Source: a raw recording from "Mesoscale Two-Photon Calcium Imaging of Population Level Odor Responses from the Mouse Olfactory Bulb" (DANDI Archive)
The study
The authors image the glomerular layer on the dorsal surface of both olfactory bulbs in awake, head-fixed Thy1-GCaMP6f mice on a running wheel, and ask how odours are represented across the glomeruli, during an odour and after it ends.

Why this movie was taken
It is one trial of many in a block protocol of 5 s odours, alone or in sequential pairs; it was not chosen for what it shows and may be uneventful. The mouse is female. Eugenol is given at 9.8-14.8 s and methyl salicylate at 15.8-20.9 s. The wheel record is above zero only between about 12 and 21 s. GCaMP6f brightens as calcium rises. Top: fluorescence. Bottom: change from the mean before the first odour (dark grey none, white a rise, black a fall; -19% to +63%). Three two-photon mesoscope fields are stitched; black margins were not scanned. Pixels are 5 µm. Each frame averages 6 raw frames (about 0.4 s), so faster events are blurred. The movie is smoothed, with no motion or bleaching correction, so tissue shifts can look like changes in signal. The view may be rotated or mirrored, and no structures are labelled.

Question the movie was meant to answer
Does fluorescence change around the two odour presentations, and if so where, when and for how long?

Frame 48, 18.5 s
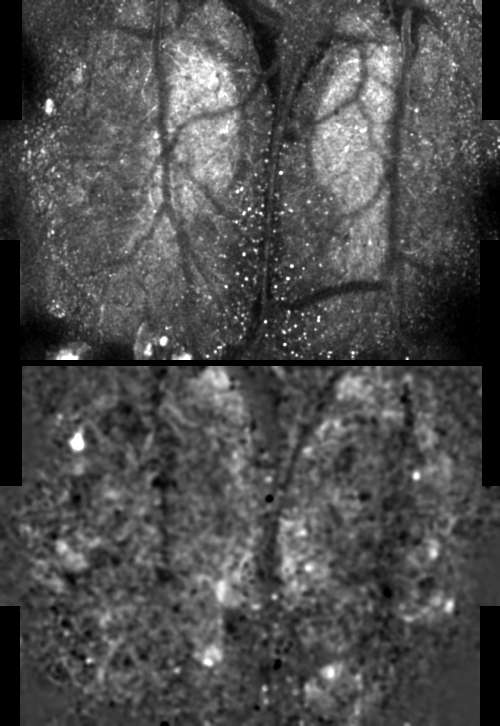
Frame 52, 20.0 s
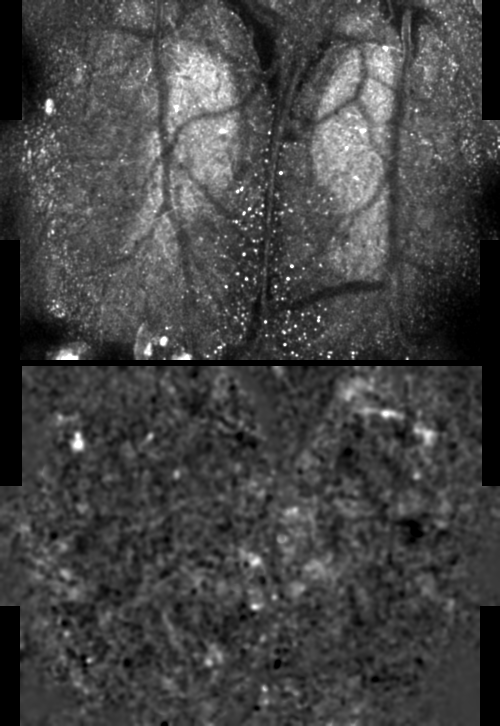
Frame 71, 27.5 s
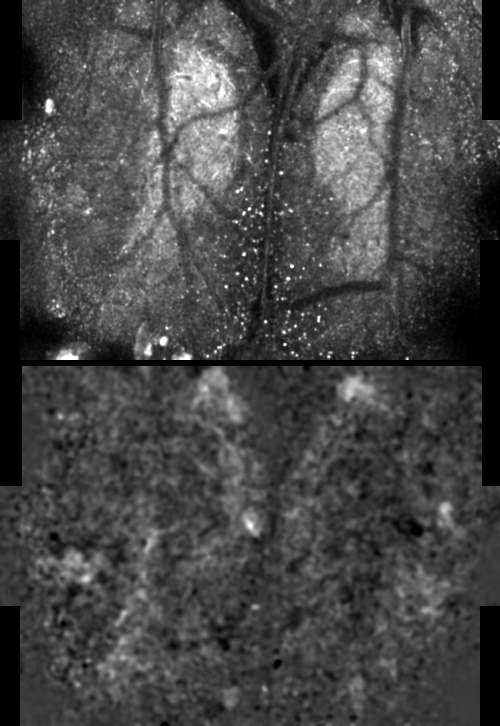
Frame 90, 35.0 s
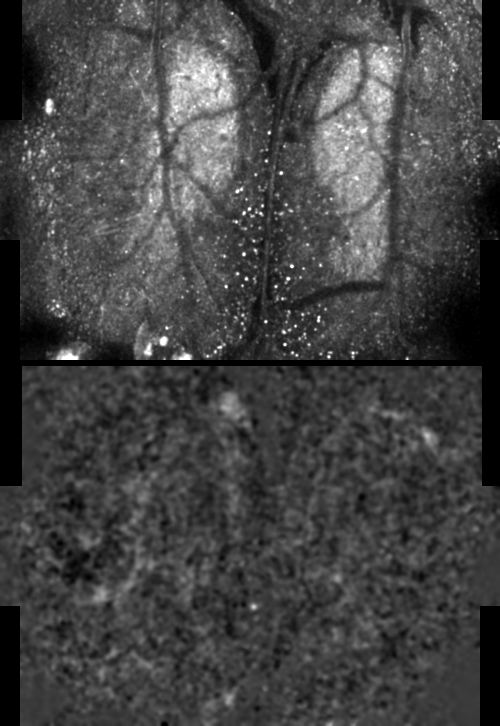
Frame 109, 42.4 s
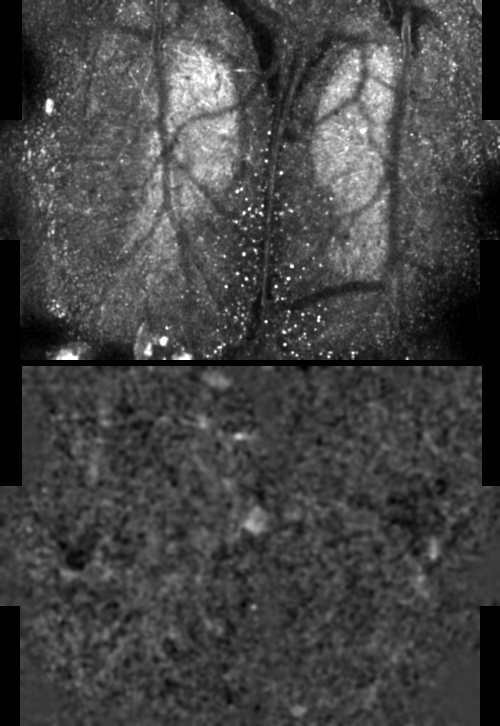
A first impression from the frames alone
The glomerular region eugenol drove hardest is repeatedly below its pre-odour level for about 20 s afterwards. Seen: the region overlapping or adjoining the strongest eugenol tuft is dark at 20.4, 23.6, 30.6, 33.8, 35.0 and 42.4 s, interrupted by brief rises (for example 22.0 and 27.5 s). The notes mention the low only at about 30 to 31 s and conclude there is no sustained after-response. A lasting negative after-effect would be one. Inference: possible mechanisms are lower spontaneous sensory drive after receptor adaptation, prolonged interneuron inhibition, or intrinsic after-hyperpolarisation. Caution: this cluster fired at 3.1 s, so its baseline mean is raised, and bleaching is uncorrected. Lows at 46.0 and 52.6 s lie nearby and may belong to another cell.

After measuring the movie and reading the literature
No lasting dip shown in eugenol's strongest glomerulus
In this one trial, the spot that responded most to eugenol shows one clear dark spell and several brief ones, but its average level over the next 20 seconds is not lowered, and some of the dark patches belong to its neighbours, so a lasting after-effect of the odour is not shown.

The tests this claim most needs, repeat eugenol trials and blanks for the same glomerulus, cannot be run on the files offered. What follows is one glomerulus in one trial.

Glomeruli that respond to an odour can fall below their resting level once it ends. The first reader saw repeated dark patches at or beside the glomerulus eugenol drove hardest and asked whether they are such an after-effect lasting about 20 s.

The dark patches can be measured, but they are not one site. I outlined the driven tuft from its response, about +43% above surrounding tissue. Of six named moments, the low is mainly on the tuft in three (30.6, 33.8, 35.0 s), on a neighbour in two and on both in one. Neighbouring tissue outside the tuft did not respond to eugenol; it brightened during methyl salicylate, then dipped, and is not positively correlated with the tuft.

Nor is the low sustained. The tuft is above its pre-odour level at 21-25 s (+6.3%) and 25-30 s (+2.6%), low at 30-35 s (-8.4%), and near zero from 35 s. Its mean over 20.9-43 s is -0.04%, ordinary among 511 patches. Frames below -8% are as common later (10 of 43) as in the claimed period (10 of 56).

Some measurements favour the first reader. The 30-35 s low is the deepest of its length in the record outside the odours. The tuft's quiet level is lower in every matched window after the odours than in the 25 frames before them, and slightly lower in the claimed period than later. I therefore leave about 10% for a eugenol after-effect. The pre-odour stretch is short, the lows do not fade by the end, and a second odour, a bout of running and a small uncorrected shift come in between.

Troughs between bursts in an unusually restless glomerulus remain the best account; their cause is untested. The short excerpt, a baseline that contains a burst, and missing motion correction could all enlarge the impression. Bleaching is unlikely.

In the five other movies, all from other mice and odours, 3 of 50 strongly driven sites stay low over the 22 s after the last odour, and 0 of 10 here, about what chance gives. Brief early undershoots do occur, for instance at two sites of rec_16120034, so the measure can find them.

The source paper already reports suppression of ON-responding glomeruli after offset, averaged over trials. Nothing new is left. The observation is partly right, the lasting after-effect is not supported, and interest is low. Motion-corrected averages of the ten solitary eugenol trials would settle it.

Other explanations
1. Eugenol after-suppression of T lasting about 20 s: about 10%. For: suppression of ON glomeruli is known in this data set; 30-35 s low; lower floor; the mean of 94% of 25-frame windows in the claimed period is below the pre-odour mean, against 32% later. Against: T is above baseline at 21-30 s, the mean over 20.9-43 s is about zero, floor lows persist to the end, and methyl salicylate intervenes.
2. Methyl-salicylate undershoot in the neighbour: about 30% for the 20-25 s lows only. For: D2 rose at 16-20 s, then fell below baseline. Against: one trial, rise coincides with running and a small shift, fall begins at 20.0 s before odour end, D2 is +5.3 at 30-35 s and again -5.3 at 35-43 s.
3. Raised baseline from the 3.1 s event: contributor; lowers the rest by about 1% at T and 2.5% at D.
4. Tissue shift or focus change after running: contributor, about 15%. Dot pairs in the difference maps last after the run; measured shift up to about 0.2 px; gradient-plus-Laplacian fit does not predict the lows (R2 0.19, 0.07). Focus change not excluded.
5. Bleaching: unlikely; mean brightness is not falling steadily.

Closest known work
Nearest opened: PMC13066794 (source): same preparation and general idea, suppression of ON glomeruli after offset; differs in averaging ten trials over hundreds of glomeruli with motion correction. Nothing new is left over from the present claim. PMC13116878 (opened, passages): uneven basal activity of awake glomeruli, with ongoing calcium fluctuations in those of high basal activity; not about odour after-effects, different indicator. PMC5719977 (not opened, abstract opening only): mitral adaptation to continuous odour. PMC4463813 (not opened, abstract opening only): mitral after-hyperpolarisation and spike timing. Patterson et al. 2013 (odour afterimage) is cited by the source; my search did not return it, so not read.

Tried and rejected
Could not be run: repeat eugenol trials, blanks, odours that do not drive this glomerulus, breathing, focus.
Baseline with and without the 3.1 s event: changes zero by 1-4%, no change of conclusion. Fluorescence panel instead of change panel: same troughs. Motion regression: poor fit. Patch null: T ordinary in mean. Correlation over patches of eugenol response with later level +0.31 and +0.24, opposite to general suppression. Matched windows and trough counts: floor evidence went partly against me. Positive control: the measure finds undershoots at two driven sites of rec_16120034, -10.5 and -13.0% at 16-21 s, where the pre-odour standard deviation is 8.6 and 8.9% a frame.
Could the processing have produced it? Six-frame averaging and smoothing do not by themselves make a low. The short excerpt before the odour, the mean baseline containing a burst, and missing motion correction could produce or enlarge the impression of lasting lows.
A stronger persistent dark wedge on the other bulb (x 410, y 155; -9.9%, below all null patches) was not pursued; it is already dark during the odour.

